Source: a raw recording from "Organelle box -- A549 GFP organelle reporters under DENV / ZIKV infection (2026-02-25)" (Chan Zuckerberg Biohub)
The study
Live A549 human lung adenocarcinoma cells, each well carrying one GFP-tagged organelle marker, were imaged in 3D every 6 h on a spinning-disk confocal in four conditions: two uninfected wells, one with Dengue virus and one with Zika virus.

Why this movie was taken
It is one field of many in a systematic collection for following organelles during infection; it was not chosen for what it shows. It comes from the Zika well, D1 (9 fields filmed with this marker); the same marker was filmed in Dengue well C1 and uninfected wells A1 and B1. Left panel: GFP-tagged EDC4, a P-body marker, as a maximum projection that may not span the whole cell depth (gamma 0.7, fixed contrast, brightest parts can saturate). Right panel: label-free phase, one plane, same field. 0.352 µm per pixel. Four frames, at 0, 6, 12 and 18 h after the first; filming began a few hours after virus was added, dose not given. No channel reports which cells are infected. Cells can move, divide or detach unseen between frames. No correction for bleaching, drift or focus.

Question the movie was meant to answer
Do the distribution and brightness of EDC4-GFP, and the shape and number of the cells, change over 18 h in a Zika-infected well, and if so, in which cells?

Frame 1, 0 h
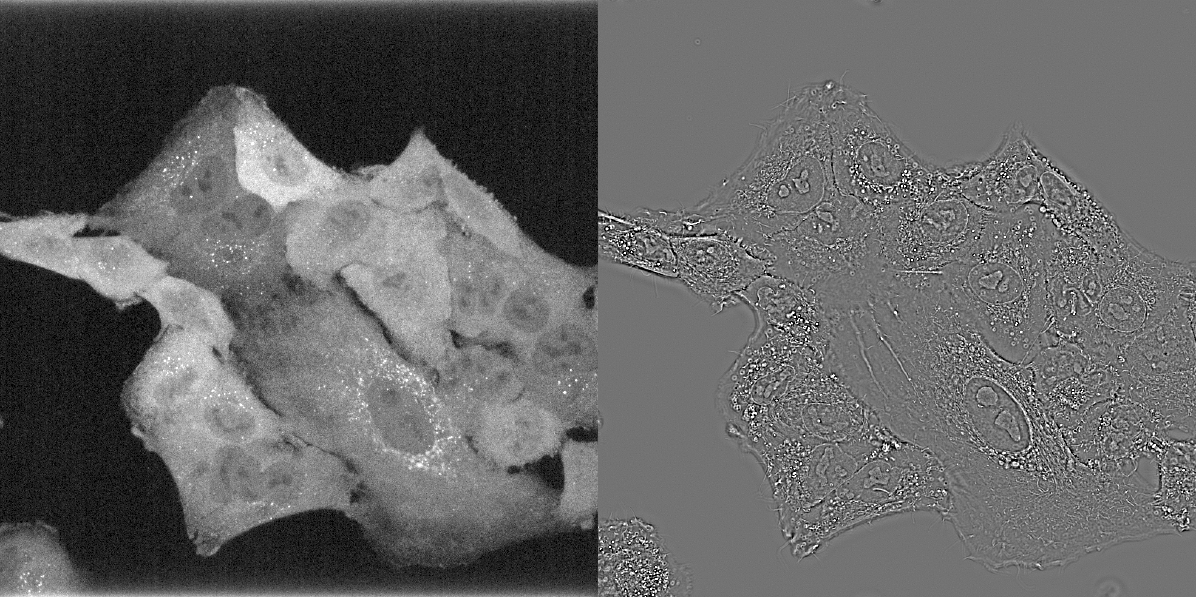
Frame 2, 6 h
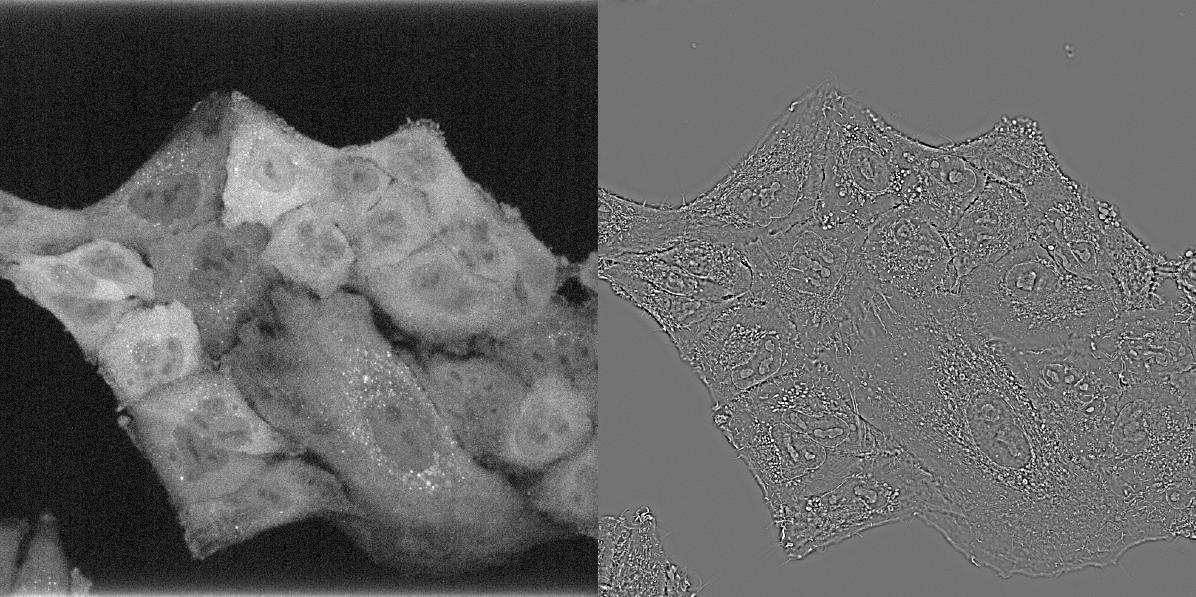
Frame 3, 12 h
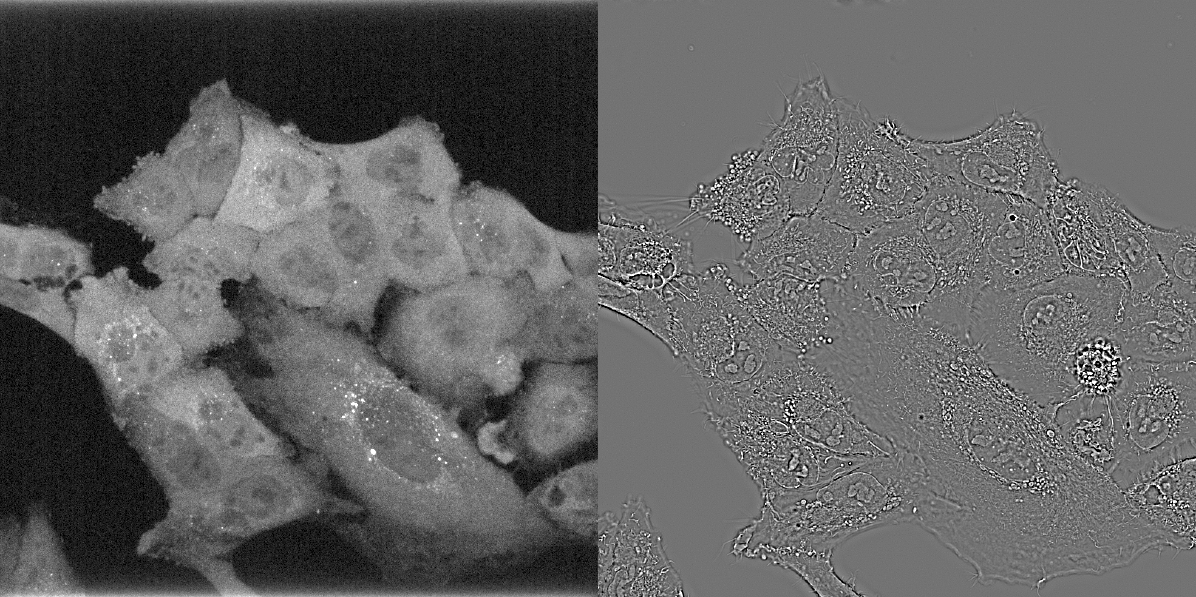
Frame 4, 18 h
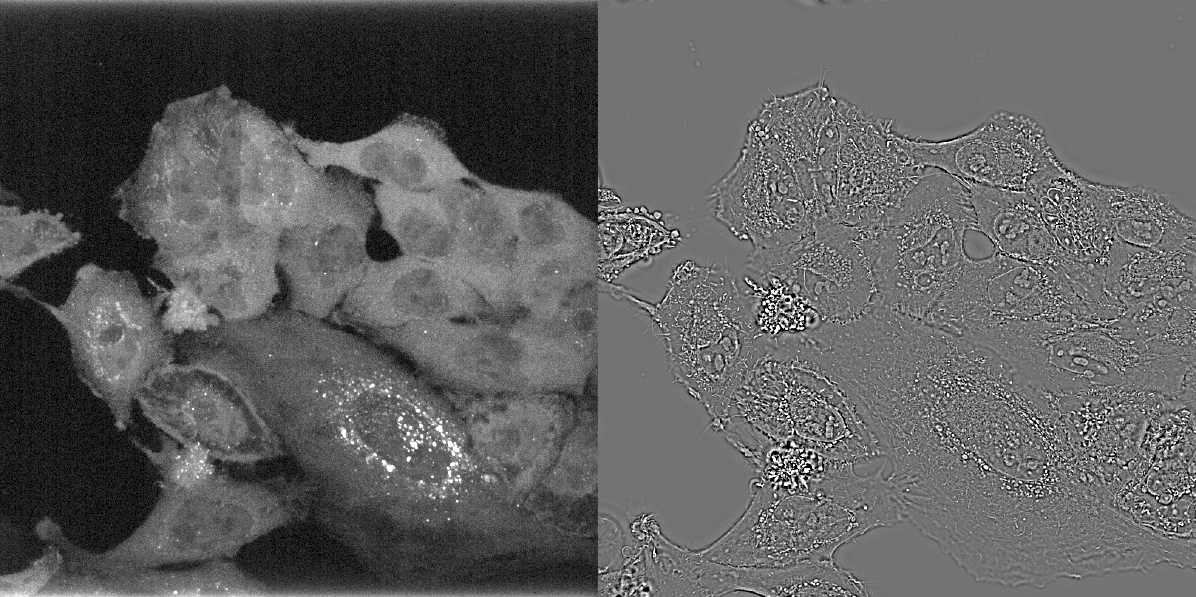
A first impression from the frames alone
EDC4-GFP forms bright linear and curved structures along granule chains and the nuclear border. Seen: beside the disc the signal is no longer only punctate but runs in short bright lines, one following the nuclear edge. Known: P-bodies are normally round. Inference: EDC4 may coat or be squeezed between membranes, line up as small P-bodies along microtubules or ER, or form aggregates; folded membrane with trapped cytoplasm or autofluorescence could look alike. A non-round EDC4 assembly is not explained by the background.

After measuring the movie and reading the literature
Green lines trace granule chains in one cell
In one cell of a Zika-infected well the green P-body channel shows short bright lines lying on chains of granules beside the nucleus, but fainter ones appear in cells with almost no green tag and broader ones in an uninfected cell, so a new shape of P-body is not needed to explain them.

What could not be tested comes first. Separating an EDC4 assembly from a row of P-bodies needs single z-planes and a second P-body marker; separating either from autofluorescence needs untagged infected cells or another emission band. None is available, and no channel marks infection. The comparison with uninfected cells partly went against the first reader.

The lines themselves are real, in 1 cell at 18 h: two lines, 12.8 and 6.2 µm, with linearised excess 68 and 57. One of four arbitrary paths reached 69, so brightness alone is not special; the shape and its match to phase are. The long line lies on a granule chain to within about a pixel. It is beaded, 1.2 µm wide, and a strict threshold breaks it into two pieces. Puncta and short segments already rim the GFP-poor disc at 12 h.

A tagged cell in ZIKV_4, from the same well, repeats the pattern at 12 and 18 h. In that field, dark cells with nucleus and cytosol no brighter than empty background also show curved lines on granules: 3 of 3 hand-chosen arcs, excess 21-30, and the dark patch tracks granules in 4 of 4 frames. Inference: part of the signal is autofluorescence. It is not the whole: at matched granule density, dark cells reach 4-8, tagged line cells 13-16 in the clearest windows and 3 in ZIKV_4 at 18 h. An uninfected tagged area reaches 11-13, so granule-belt signal is not peculiar to the Zika well, although its bands look broader.

Sharp lines were not seen by eye in ZIKV_6, one Dengue or two uninfected fields. Automated scores overlapped between conditions. The claim is therefore limited to the cells counted, with no Zika effect asserted.

The maximum projection and reduced resolution could have made the linear form, by merging puncta at different depths. They would not by themselves align it with phase granules.

The disc resembles the perinuclear ER compartment of flaviviruses (PMC10754076); mitochondria and lysosomes are known sources of green autofluorescence (PMC3284545). No paper accompanies the record, and no linear EDC4 in Zika infection was found.

Verdict: observation confirmed, meaning undecided. I favour mixed signal on a compacted granule belt (about 55%), then rows of ordinary P-bodies (28%); a linear EDC4 assembly is unlikely (7%). Parallel untagged infected cells and single z-planes would settle it.

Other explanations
1) Row of ordinary P-bodies on granules, microtubules or the rim, merged by projection, as the main cause: about 28%. For: beading; breaks into pieces; puncta at the rim at 12 h; brighter than dark-cell lines. Against: faint lines in cells without visible diffuse GFP. Needs single z-planes; not run.
2) Linear EDC4 assembly or EDC4 coating membrane: about 7%. For: excess above dark cells; arc at the disc/nucleus border. Against: follows granules; similar, broader bands in uninfected cells. Needs a second P-body marker or endogenous EDC4; not run.
3) Folded membrane, trapped cytoplasm or local thickness: about 8%. For: tagged cells have diffuse GFP and retracting edges look bright. Against: faint lines where diffuse GFP is absent.
4) Noise, drift, saturation or display: about 2%. Against: well above local noise, unsaturated, matched by an independent phase channel. Gamma raises dim lines but linearised values were used.
Zika as cause: untested; no infection marker, one Zika well.

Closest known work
Nearest: PMC10754076 (opened, keyword passages): flaviviruses concentrate ER into perinuclear main replication compartments. Same: juxtanuclear compartment. Differs: ER, and no EDC4 or P-body in the passages returned.
PMC12968617 (opened, keyword passages): vimentin cage in Dengue/Zika infection. Same: perinuclear filamentous boundary. Differs: vimentin.
PMC3284545 (opened, keyword passages): states that autofluorescence is largely in mitochondria and lysosomes, and that FAD excited at 488 nm emits green; radiation raises it. Same: basis for the autofluorescent part. Differs: radiation and flow cytometry, not virus or lines.
PMC10978804 (opened, keyword passages): EDC4-marked P-bodies in U-2 OS, one to two per cell, more with arsenite. Differs: no virus, no lines in the passages.
PMC7370233 (opened, keyword passages): XRN1-DCP1/2 aggregation in RNA-virus infection. Differs: no linear EDC4 in the passages.
PMC6861930 (opened): A549 nanoparticle study; nothing on autofluorescence in the passages.
PMC12475165 (abstract only): Ebola VP35 binds EDC4; no lines described.
Left as new, if real: linear, granule-aligned EDC4 signal at the rim of a disc in a Zika well. None found in title/abstract searches of open papers.

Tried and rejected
Counts of elongated bright objects in 6 movies did not separate Zika from controls; merged P-bodies and cell borders dominated. Mean GFP excess on granular pixels over whole fields was near zero in all 6. A sliding-window GFP/granule score at 12 and 18 h flagged 12 and 19% of windows in the main movie, 19 and 11% in ZIKV_6, 22 and 23% in ZIKV_4, 4 and 4% in DENV_1, but also 7 and 14% in uninfected1_6 and 3 and 1% in uninfected2_8; windows overlap and include P-body clusters, so it does not establish a Zika effect. The automatic dark-region search mostly found empty edges. Not possible here: z-planes, untagged A549, second emission band, second marker, infection stain.

